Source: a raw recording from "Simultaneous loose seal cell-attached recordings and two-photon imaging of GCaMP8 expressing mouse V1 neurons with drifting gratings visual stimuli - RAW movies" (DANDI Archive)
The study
The authors test jGCaMP8 calcium sensors in layer 2/3 neurons of mouse primary visual cortex. Two-photon imaging is combined with a loose-seal pipette recording action potentials from one neuron, to ask how quickly and reliably fluorescence reports them.

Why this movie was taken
It is one jGCaMP8m recording (AAV, synapsin promoter; brighter as calcium rises) from a lightly anaesthetised male mouse, about 95 µm deep. Top panel: fluorescence, fixed contrast. Bottom: dF/F in the same field, against each pixel's 25th percentile in this clip, from -12.4% (black) to +81.6% (white). The pipette-recorded putative pyramidal neuron is about 30% from the left and 36% from the top of each panel. Pixels 0.42 µm. Acquired at 120 Hz; 20 raw frames averaged per frame (about 0.17 s), so single spikes are not resolved in time. Lightly smoothed; no motion or bleaching correction. The clip covers 0-32.8 s, the end of a longer recording. Full-field gratings (1 Hz) to the opposite eye: 225° 0-0.3 and 2.4-4.4 s; 270° 6.5-8.5; 45° 10.5-12.5; 270° 14.6-16.6; 45° 18.7-20.7; 180° 22.7-24.7; 90° 26.8-28.8 and 30.8-32.8.

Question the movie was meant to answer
Does fluorescence of the recorded neuron, other cell bodies and neuropil change over time, and how does any change relate to the gratings and recorded spikes?

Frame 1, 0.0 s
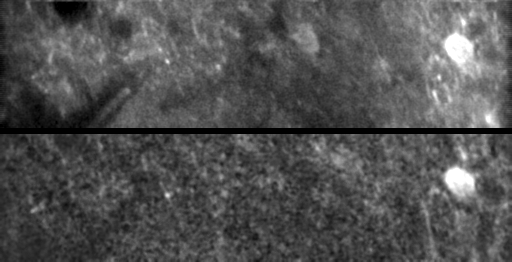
This is layer 2/3 of mouse visual cortex, where pyramidal cells and interneurons sit in a dense felt of axons and dendrites, the neuropil. Action potentials open voltage-gated calcium channels; calcium enters the soma and dendrites, binds jGCaMP8m and brightens it, then pumps and buffers bring it back down. Many V1 neurons are known to prefer particular orientations or directions, so the gratings test which cells are driven, while the pipette gives true spikes for one putative pyramidal cell.

The clip opens in the last 0.3 s of a 225° grating. One cell body near the right edge is strongly active: much of its soma is saturated in dF/F, so its calcium is well above its own quieter level, and the brightness is not just high expression. A short process above it and a thin neurite below and to its left are also raised; these may be its dendrites or belong to other cells. The neuropil as a whole sits mildly above its quiet level, by about 13%. The paler soma right of centre and the recorded neuron do not exceed that background, and the pipette logs no spike here. Because the onset came before the clip, the active cell could be answering the grating or firing spontaneously.

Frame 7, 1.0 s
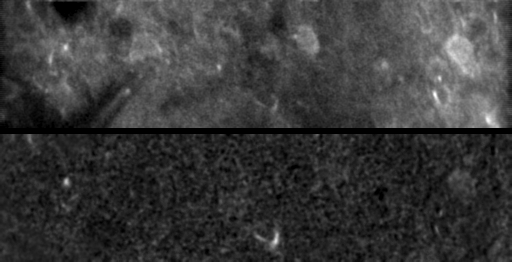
The strongly active neuron near the right edge is clearing its calcium: its soma falls from saturation to a faint residue within a second, steeply at first and then more slowly. No rebound interrupts the fall, so any further firing was probably too weak to offset pumps, buffers and unbinding from the sensor. The drop has begun by 0.2 s, around the grating's end, which fits loss of visual drive or the end of a spontaneous burst.

The diffuse neuropil signal also sinks, from about 13% to near 1% above baseline by 1.0 s. The tissue stays in place while it does so, so waning activity in many axons and dendrites is the likely cause. The thin neurite below the active cell brightens again at 0.5 s while that soma keeps falling, suggesting it belongs to another cell or had a local calcium event. During the blank, a V-shaped process near mid-field lights at 0.7 s, fades, then lights again by 1.0 s, consistent with separate spontaneous events. The recorded neuron shows no transient and fires no recorded spike.

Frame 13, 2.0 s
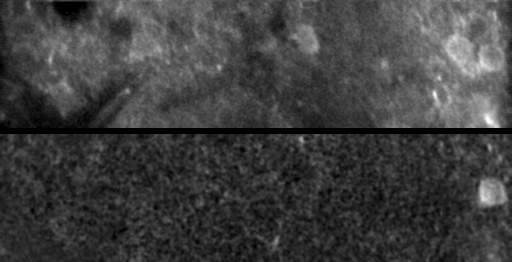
A second neuron, touching the previously active one near the right edge, fires during the blank. Its soma was indistinguishable from background through 1.7 s, rises within one averaged frame by 1.8 s, and is only slightly dimmer at 2.0 s. That abrupt rise fits a spike or short burst opening calcium channels, with slower clearance just starting. Because it comes about 1.5 s after the last grating and before the next, it is probably spontaneous. The rim is brighter than the centre at first, as expected if jGCaMP8m is largely kept out of the nucleus. The first neuron keeps fading to baseline, so these neighbours are not active together here.

The V-shaped process stays elevated, strongest around 1.2-1.3 s, and is nearly dark by 2.0 s, suggesting repeated input or firing rather than one brief event. Other neurite segments flash for only a frame or two, including one above the newly active soma at 1.5 s, whose parent cell is unclear. The recorded neuron and broad neuropil show no clear transient.

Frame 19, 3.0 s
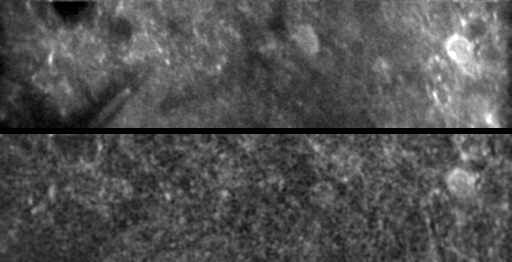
The first active neuron is firing again, now about half a second into the new 225° grating. Its soma rises only in step with the surrounding neuropil through 2.8 s, then brightens abruptly by 3.0 s to about twice that background, strongest in the rim. It was also active at the end of the previous 225° grating, which strengthens the case for visual drive, though two episodes do not establish it. The delay after onset at 2.4 s could reflect the 1 Hz grating reaching an effective phase.

Its neighbour, which fired in the blank, drops steeply by 2.2 s and is near baseline by 2.5 s, with no grating-linked recovery, as expected after a brief burst.

Diffuse neuropil signal climbs from below baseline at 2.3 s to about 12% by 2.7 s, consistent with grating-driven axons and dendrites; in other work, V1 neuropil responds to gratings more reliably than nearby somata [PMC5519560]. The tissue moves by no more than about 0.1 µm during the rise, so movement is a poor explanation for it, although a slight displacement may give some neurites their paired light and dark edges. A short process bordering the dark vessel-like gap also lights at 2.8 s, more like activity than an edge effect. The recorded neuron shows no distinct transient above this background.

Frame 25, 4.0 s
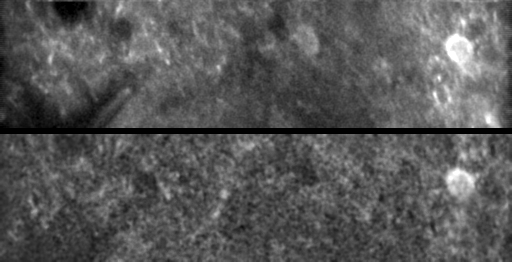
The first active neuron near the right edge fires twice in this grating, about one second apart. Its soma loses more than half of its excess calcium by 3.2 s, stays level with the surrounding neuropil from 3.3 to 3.8 s, then brightens abruptly across the whole cell body at 4.0 s, more strongly than at 3.0 s. That spacing matches the 1 Hz stimulus, so the cell probably fires when a preferred part of the pattern crosses its receptive field, as simple cells do; most orientation-selective layer 2/3 cells in mouse V1 are reported to be of that type [PMC5039332]. Two cycles are suggestive, not proof. Its activity near the end of the earlier 225° grating fits the same rhythm.

The adjoining soma above it shows a weak rise at 3.7 s that is fading by 3.8 s, possibly a brief discharge. An oblique mid-field neurite lights at 4.0 s. The thin neurite below the active cell, lit from about 3.2 to 3.8 s, drops out at 4.0 s; the tissue hardly moves then, so falling calcium in that neurite is a reasonable reading. Neuropil stays raised throughout. The recorded neuron is slightly darker than the surrounding neuropil, with no transient and no recorded spike.

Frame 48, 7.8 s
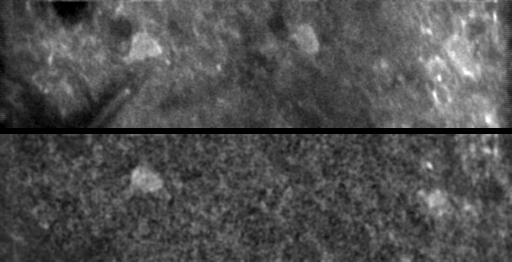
The recorded putative pyramidal neuron shows the first two calcium transients of the clip, both in the 270° grating. Its soma, at baseline at 6.5 s, rises by 6.7 s and peaks at 6.8 s, about 0.3 s after onset; it falls back to the surrounding level by 7.2 s, then brightens more strongly at 7.7 s, 1.2 s after onset. The pipette agrees, with 5 spikes at 6.6 s and 7 at 7.4-7.8 s. The one-second repeat fits firing locked to the 1 Hz pattern. The pale mid-field soma also brightens, at 7.5 s, so it may share this preference at a different phase.

After the 225° grating, the first active neuron has lost most of its calcium by 4.7 s and stays level with its surroundings during 270°, which fits orientation or direction tuning. In the blank, the neighbour that fired earlier discharges weakly at 4.7 s and again at 5.5 s, when the V-shaped process and a ring-shaped soma below the first active cell light in the same moment and neuropil rises briefly. With no grating on, this is probably a small spontaneous network event. The thin straight neurite below the active cell is also lit at 4.7 s and has faded by 6.0 s.

Neuropil reaches its lowest level by 6.5 s, then rises within about 0.3 s of the 270° grating, consistent with driven axons and dendrites. Branching processes light at 7.0-7.5 s; by 7.7 s a soma-sized patch below and beside the first active cell is also raised.

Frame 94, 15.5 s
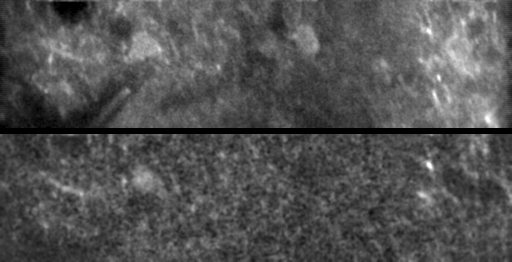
The recorded putative pyramidal neuron fires strongly in the second 270° grating: its soma is level with the neuropil at 14.5 s and saturated at 15.0 s, while a thin curved process leaving it, probably a dendrite, also fills with calcium. The pipette counts 15 spikes over 14.5-15.0 s, the first close to or just before the listed onset, against 5, 7 and 3 in the bursts of the first 270° grating, so the larger signal reflects more spikes. The last of those earlier bursts, at 8.4 s, gives a transient at 8.5 s, completing a run of three at roughly one-second steps. By 15.5 s the soma has lost more than half of its peak, showing fast clearance and sensor unbinding. During 45° it fires one spike, at 12.3 s, with no transient that stands out from the neuropil.

During 45°, a soma beside the pale mid-field cell brightens at 11.7 and 12.5 s but is weaker at 12.0 s, when a different soma-sized patch is active; the two probably prefer different grating phases.

Neuropil sinks to a minimum near 13.7 s. At 14.2 s, still in the blank, a large soma at the far left bursts to saturation and fills several processes with calcium, while neuropil across the field jumps to grating-like levels. This comes about 0.4 s before the grating, so it is probably a spontaneous network event, and part of the raised neuropil in the next grating may be carried over from it.

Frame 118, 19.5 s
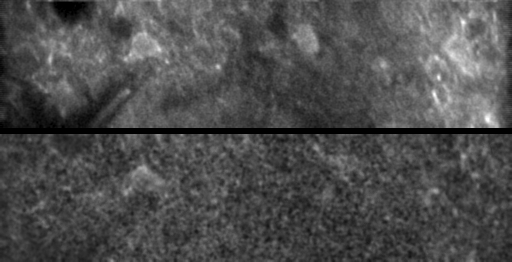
The recorded putative pyramidal neuron fires again late in the 270° grating and then weakly during the second 45° grating. During 270°, its soma rebounds from 15.5 s to a second peak at 15.7-15.8 s, about a second after the first, matching 6 spikes at 15.5-15.8 s, then fades towards baseline by 17.5 s. In 45° it brightens at 19.5 s, 0.8 s after onset, when the pipette records 3 spikes at 19.4-19.6 s; a lone spike at 18.8 s leaves no clear trace. So the cell is not silent to 45°, but it is driven far less than by 270°. This weak signal is strongest along the upper side of the soma and continues into the tissue just above, so an overlying neurite may add to it.

The pale mid-field soma fires twice in the same 270° grating, at 15.8 s and again at 16.6 s as the grating ends, each time brightest in the rim and losing about half its signal within 0.2-0.3 s; a fainter residue lasts to about 17.5 s. It shares the recorded cell's preference for this grating, though with a later phase.

Neuropil falls to a deep minimum in the blank at 18.1-18.5 s, with one thin neurite lit at 18.1 s, probably spontaneously. Its strong recovery by 19.5 s repeats the grating-linked pattern and favours visually driven axons and dendrites.

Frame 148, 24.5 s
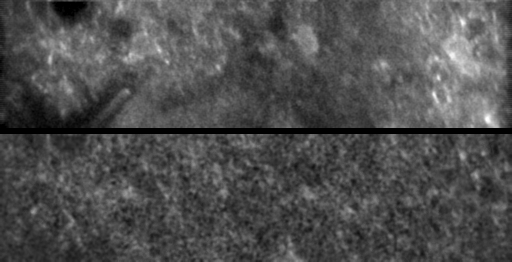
The local network goes through another full cycle: grating drive ends, the neuropil quiets, and a new direction recruits it again. Neuropil calcium is still raised at 20.5 s, late in the 45° grating, but has dropped sharply by 21.1 s and stays low at 22.8 s, just after 180° begins. By 23.6 s it is high again, and it holds at 24.5 s. The tissue hardly shifts across this cycle, so the repeated timing favours driven axons and dendrites.

During 45°, the soma beside the pale mid-field cell, which also answered the first 45° grating, peaks at 19.6 s and again near 20.6 s, one grating period apart as before; it looks like a phase-locked 45° cell. The first active neuron near the right edge brightens weakly at 19.6-19.8 s. Since 45° and 225° share an orientation, its stronger 225° response suggests a direction bias along that axis. A different soma, below and to the left of it, fires at 20.3 s and has cleared by 21.1 s.

The recorded neuron has lost its 45° transient by 20.3 s; a single spike at 20.5 s barely registers, and the pipette records none during 180°, so that direction does not fire it in this trial.

In the blank at 22.0 s, a short neurite above the first active cell lights strongly while the somata stay quiet, probably spontaneous activity in a process whose soma is elsewhere. At 24.5 s a patch at the lower field edge brightens, perhaps a partly visible cell.

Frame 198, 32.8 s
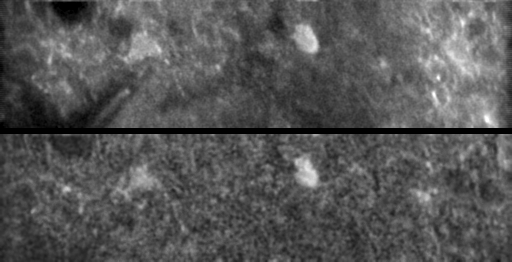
The recorded putative pyramidal neuron fires in paired bursts in both 90° gratings. In the first its soma peaks at 27.1 s and, more strongly, at 28.1 s, with 8 and 9 spikes recorded. In the second it peaks at 31.1 s, loses more than half by 31.8 s, peaks again near saturation at 32.0-32.3 s and is fading at 32.8 s, with 8 and 13 spikes. The spacing of about one second matches the 1 Hz pattern, favouring phase-locked visual drive. Since 90° and 270° share an orientation and give similar spike counts, this cell is probably tuned more to orientation than direction.

The pale mid-field soma answers 90° too, at 27.3, 28.3 and 32.5 s, each time 0.2-0.5 s after the recorded cell, but it misses the first cycle of the second grating. It still holds calcium at 28.8 s and clears by about 30 s.

In the blank, the far-left soma and its processes discharge at 25.6 s with nothing on the screen, so spontaneously. Neuropil quiets, begins to rise at 30.5 s just before the grating, dips at 31.3 s and climbs again by 32 s, so its level is not set by the grating alone. At 30.8 s, several neurites and a ring-shaped soma light together. The ring then fades over about half a second while surrounding landmarks keep their place and contrast, which fits a brief, partly synchronous burst better than a focus shift.

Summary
Spikes admit calcium that brightens jGCaMP8m, and clearance and unbinding then dim it, so this network appears as short transients on a slower neuropil rhythm. The first active neuron near the right edge fires around 225° gratings (0.0, 3.0 and 4.0 s) and weakly at 45° (19.8 s). Its neighbour fires only in blanks (1.8, 4.7 and 5.5 s), and a far-left soma bursts in blanks at 14.2 and 25.6 s, probably spontaneously. Neuropil rises during gratings and sinks between them.

The recorded neuron responds repeatedly to 270° and 90°. Transients peak at 6.8, 7.7 and 8.5 s, then more strongly at 15.0 and 15.7-15.8 s; 90° gives peaks at 27.1, 28.1, 31.1 and 32.0 s. A weak event accompanies 45° (19.5 s). The pale mid-field soma prefers the same gratings, firing at 7.5, 15.8, 16.6, 27.3, 28.3 and 32.5 s. A soma beside it follows 45°, with peaks about a second apart in both presentations.

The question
The movie largely answers it. The recorded neuron's fluorescence follows its spikes: all ten clusters of three or more spikes have a somatic transient, and larger clusters give larger ones (correlation of spike count with surround-subtracted peak about 0.9 over 13 clusters). None of the three isolated single spikes examined (12.3, 18.8 and 20.5 s) stands out, so a flat trace does not mean silence; in other V1 recordings most single spikes also go undetected under population imaging conditions [PMC8060029].

Spikes total about 15 and 22 in the 270° gratings, 17 and 21 in the 90° gratings, 1 and 5 in the 45° gratings and none in 225° or 180°. Bursts come about 0.3-0.4 s and again about 1.2-1.3 s after onset, fitting phase-locked drive by the 1 Hz pattern. The first spikes of some bursts are listed up to 0.1 s before onset, which may be timing precision or chance firing. With one or two trials per direction, tuning is provisional.

Other cells follow different gratings or fire without one. Neuropil is higher in every grating than in most blanks, typically rising 0.3-0.5 s after onset, and the tissue moves too little in plane to explain it. It is not purely visual: it rises before the grating at 14.0 and 30.5 s. Two other recordings from this dataset show the same grating-linked rise, but a third does not.

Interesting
1. The recorded neuron's 45° signal at 19.5 s coincides with 3 spikes, so the cell did fire, yet the signal is biased to the upper soma and into tissue just above, which also brightens near 3-4 and 24 s without spikes. A crossing neurite probably adds to it. Confidence is moderate; subtract local neuropil in registered data.

2. The same 270° grating evokes a much larger first burst at 14.5-15.0 s (15 spikes) than at 6.6 s (5 spikes). The second trial follows a spontaneous surge at 14.2 s, when a far-left soma bursts and neuropil jumps before onset. Raised network excitability could add spikes, though one pair of trials cannot show it. Confidence is high in the difference, low in the cause; compare spike count with pre-stimulus neuropil or a local field potential over many trials.

3. The pale soma, about 70 µm from the recorded cell, shares its preference for 270° and 90° but usually peaks 0.2-0.9 s later or in a different cycle. The two may share an orientation while their receptive fields meet the grating at different phases. Confidence is moderate; map both receptive fields and vary the starting phase.

